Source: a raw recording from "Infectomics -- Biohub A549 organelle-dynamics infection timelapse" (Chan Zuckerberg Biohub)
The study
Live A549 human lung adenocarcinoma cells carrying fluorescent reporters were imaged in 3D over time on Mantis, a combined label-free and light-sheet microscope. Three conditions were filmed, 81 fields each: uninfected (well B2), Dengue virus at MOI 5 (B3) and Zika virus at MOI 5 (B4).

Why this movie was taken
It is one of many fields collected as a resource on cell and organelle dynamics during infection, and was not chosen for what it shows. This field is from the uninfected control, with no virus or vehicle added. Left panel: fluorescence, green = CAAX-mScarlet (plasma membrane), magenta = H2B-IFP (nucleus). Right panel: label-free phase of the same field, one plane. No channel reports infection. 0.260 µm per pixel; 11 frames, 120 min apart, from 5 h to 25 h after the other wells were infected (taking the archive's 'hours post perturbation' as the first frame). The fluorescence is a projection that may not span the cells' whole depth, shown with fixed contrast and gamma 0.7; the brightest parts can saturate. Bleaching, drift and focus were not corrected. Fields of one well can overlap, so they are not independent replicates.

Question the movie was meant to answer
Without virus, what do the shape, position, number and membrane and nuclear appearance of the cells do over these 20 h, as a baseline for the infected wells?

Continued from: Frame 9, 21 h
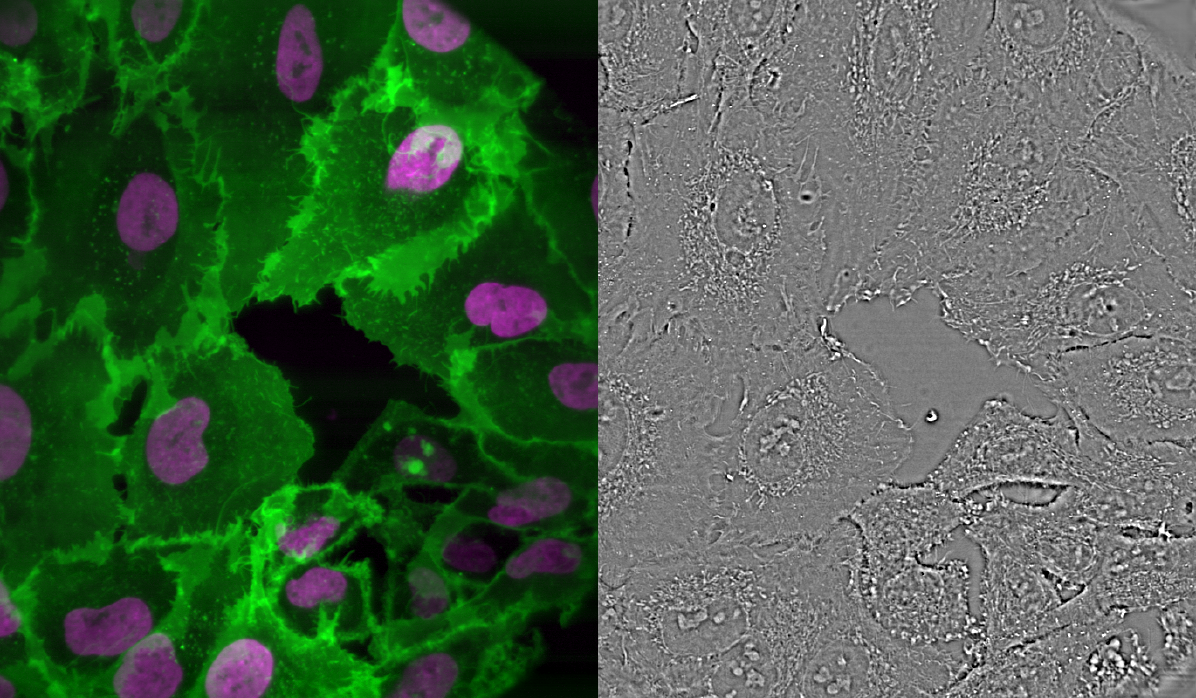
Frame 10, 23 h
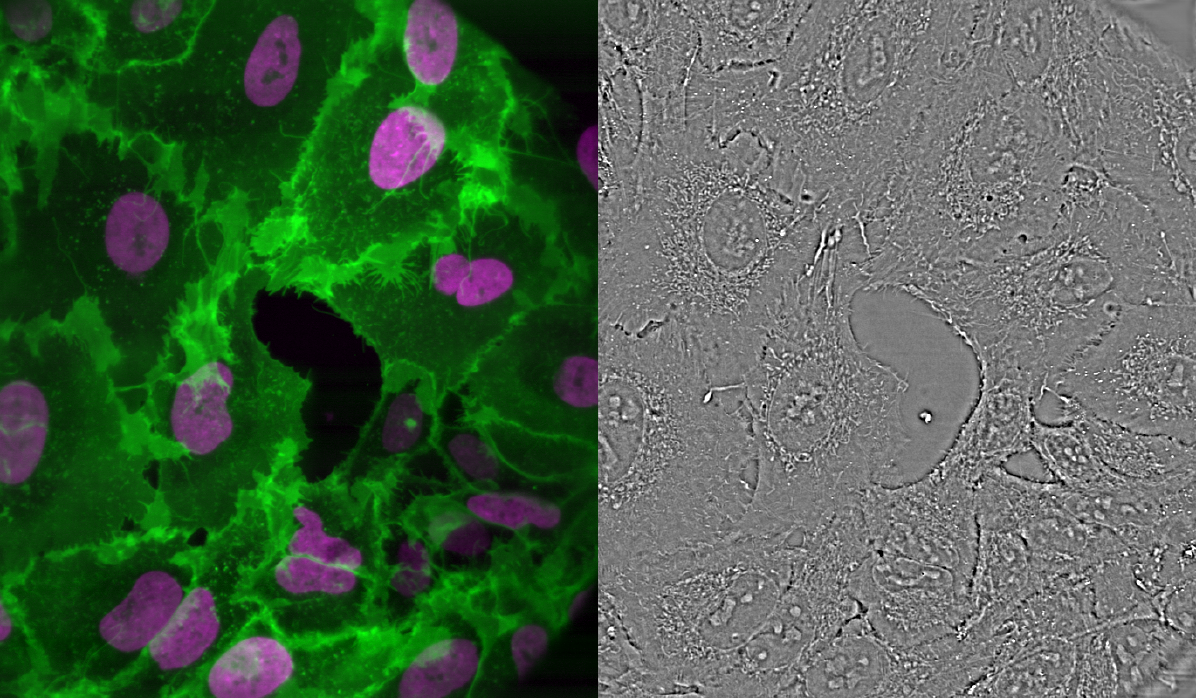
The triangular cell has now probably divided as well. Four similarly dim nuclei lie where there were three, and the two nearest its former position sit about 20 µm apart with a membrane line and a new bare pocket between them. The other two are the earlier dim daughters, moved only 6 to 8 µm, and no other nearby nucleus is dim enough to be the source; mitosis itself fell between frames. One new daughter lies narrow beside the binucleate or lobed cell, sealing the gap's right arm, and together they form a smooth, curved margin that suggests contractile tension, perhaps from actomyosin cables. The parent's membrane bodies are down to one prominent spot, in that daughter alone, consistent with fusion, clearance or unequal sharing at division.

The main gap kept closing, its area falling by about a quarter to roughly 830 µm². The wedge cell's nucleus moved toward it and its upper lobe narrowed, while a streaked membrane sheet, probably from the disc cell, reached over it, so overlap there continues. Squeezing could explain the lobe, though nuclear rotation could too. The large-nucleus cell kept its spiky overlap with its neighbour.

The bright daughters respread: their slits filled, and their flatter nuclei lie together with a membrane line between or over them. One of the right-hand cell's daughters can no longer be matched confidently. No mitotic figure is visible.

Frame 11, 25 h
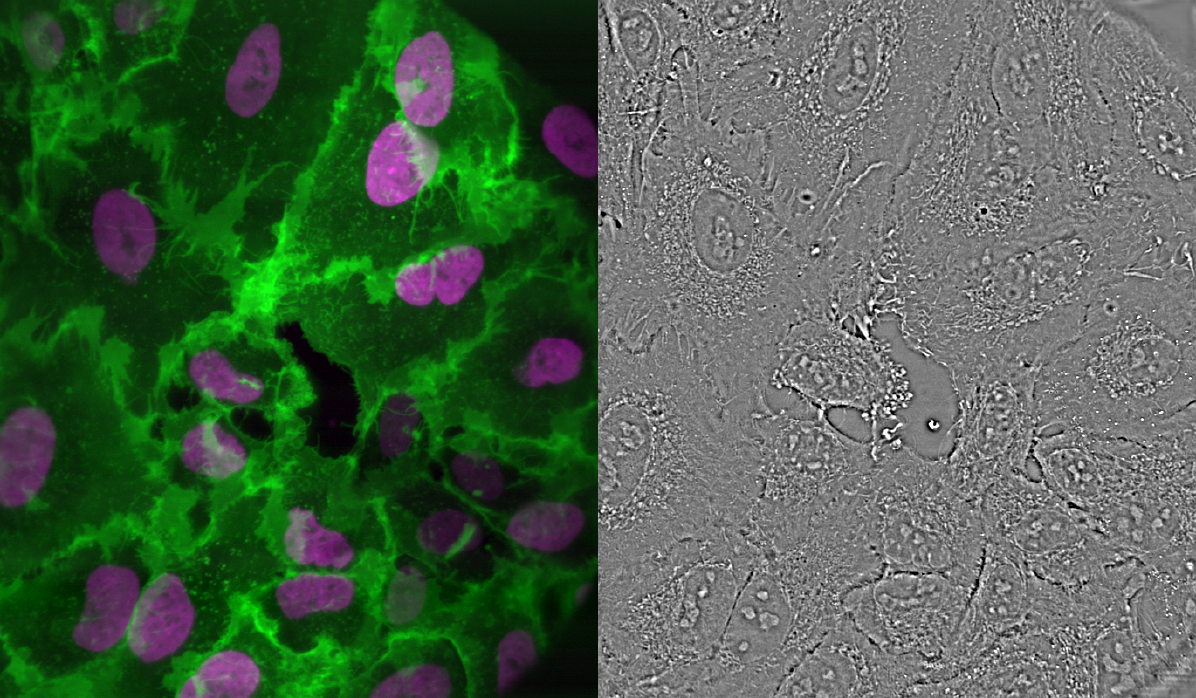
The wedge cell has now probably divided at the edge of the gap. Its large nucleus gave way to two smaller ones of similar H2B content, separated by membrane and bare slits, although mitosis fell between frames. The upper daughter is compact, with a dense CAAX rim and phase-bright beads toward the gap. These are probably blebs or small ruffles from respreading after cytokinesis; its nucleus shows no apoptotic condensation. The disc cell's sheet no longer covers that site, perhaps displaced by rounding.

The binucleate or lobed cell meanwhile advanced, its smooth margin becoming spiky as the gap shrank to about a quarter of its 23 h area, so active protrusion now seems to outweigh edge tension there. In the cluster, the bright daughters' nuclei slid apart, with a clear border between them in phase. The four dim nuclei each stayed within about 7 µm of their earlier positions, so none of these cells divided again. The triangular cell's two daughters stay side by side as the pocket between them narrows. The prominent membrane spot is gone, and each daughter carries only small bodies, favouring dispersal or clearance.

Without virus, then, blebbing, abnormal nuclei, transient overlap and division all belong to the baseline, and the gap remains incompletely closed.

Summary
Uninfected A549 cells filled a gap by combining crawling, spreading and division. Leading edges and cell bodies moved in separate steps: an edge ruffled and advanced, sometimes withdrew, and the nucleus followed later or not at all. Actin-driven protrusion and actomyosin contraction probably power this, but neither was labelled.

From 5 to 11 h, cells around a wide gap formed spiky or ruffled fronts and often changed direction, while others entered the field. By 15 h, bodies had moved up behind some fronts and side contacts had formed. From 17 to 23 h, the disc and wedge cells met across the gap and kept overlapping, first as a smooth crescent, then as ruffled patches and a sheet.

Divisions came late and close together: three adjacent cells probably divided between 19 and 21 h, the triangular cell between 21 and 23 h, and the wedge cell between 23 and 25 h, all inferred from paired nuclei of similar H2B signal. Several new daughters were compact, and the first bright pair respread within two hours. A narrow slit remained at 25 h.

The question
The movie answers it partly. Without virus, the cells grew crowded and largely closed the gap: bare substrate fell from about 46% of the field at 5 h to 17% at 15 h and 1% at 25 h. Visible nuclei roughly doubled, from about 13 to 25, through about five probable divisions and entry from outside. Shapes changed from isolated, spiky cells to a mostly joined sheet, though ruffles, overlaps and bare slits persisted. Most nuclei kept diffuse chromatin; lobed nuclei, a probable micronucleus and transient membrane bodies also occurred. I saw no clear death, though a blebbing patch at the field's edge at 21 h is unresolved.

Two-hour gaps hid mitosis and obscured identities. The partial-depth projection makes nuclear size and brightness unreliable: the disc cell's nucleus grew from a crescent to a full oval as more of it apparently came into view, and H2B signal in the field fell by about a quarter between 5 and 7 h. Two other fields of the same well also closed to under 1% bare, with nuclei rising only by about a quarter to two-fifths, so this field's doubling should not be taken as a baseline rate. It cannot establish differences from infected wells.

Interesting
1. Three neighbouring cells probably divided within one interval (19–21 h) and the adjoining triangular cell in the next. The triangular cell and one of the three shared unusually low H2B, so they could be sisters, which tend to have similar cycle lengths (PMC7018508); chance is also possible. Division is fairly likely; synchrony as a real property is uncertain. Ten-minute imaging with a FUCCI cell-cycle reporter and lineage tracking would test it against random timing.

2. Paired nuclear bodies travelled together from 7 to 25 h, sometimes merging into one notched outline, so this cell is probably binucleate or has one deeply lobed nucleus, perhaps after failed cytokinesis. I am confident that they stay together, but not of the cause. A lamin stain with full-depth imaging would separate the two forms; following cells through mitosis would test origin.

3. The triangular cell's membrane bodies multiplied and enlarged (13–21 h), then dwindled as it divided, leaving one spot in one daughter and finally small bodies in both. They could be macropinosomes or other endosomes, fused, recycled or dispersed at mitosis; surface folds are less likely but possible. I am moderately sure that they turn over. Fluorescent dextran uptake, Rab5/LAMP1 markers and a macropinocytosis inhibitor would test this, with faster imaging to see whether loss coincides with mitosis, and could separate baseline trafficking from virus-induced membrane change.

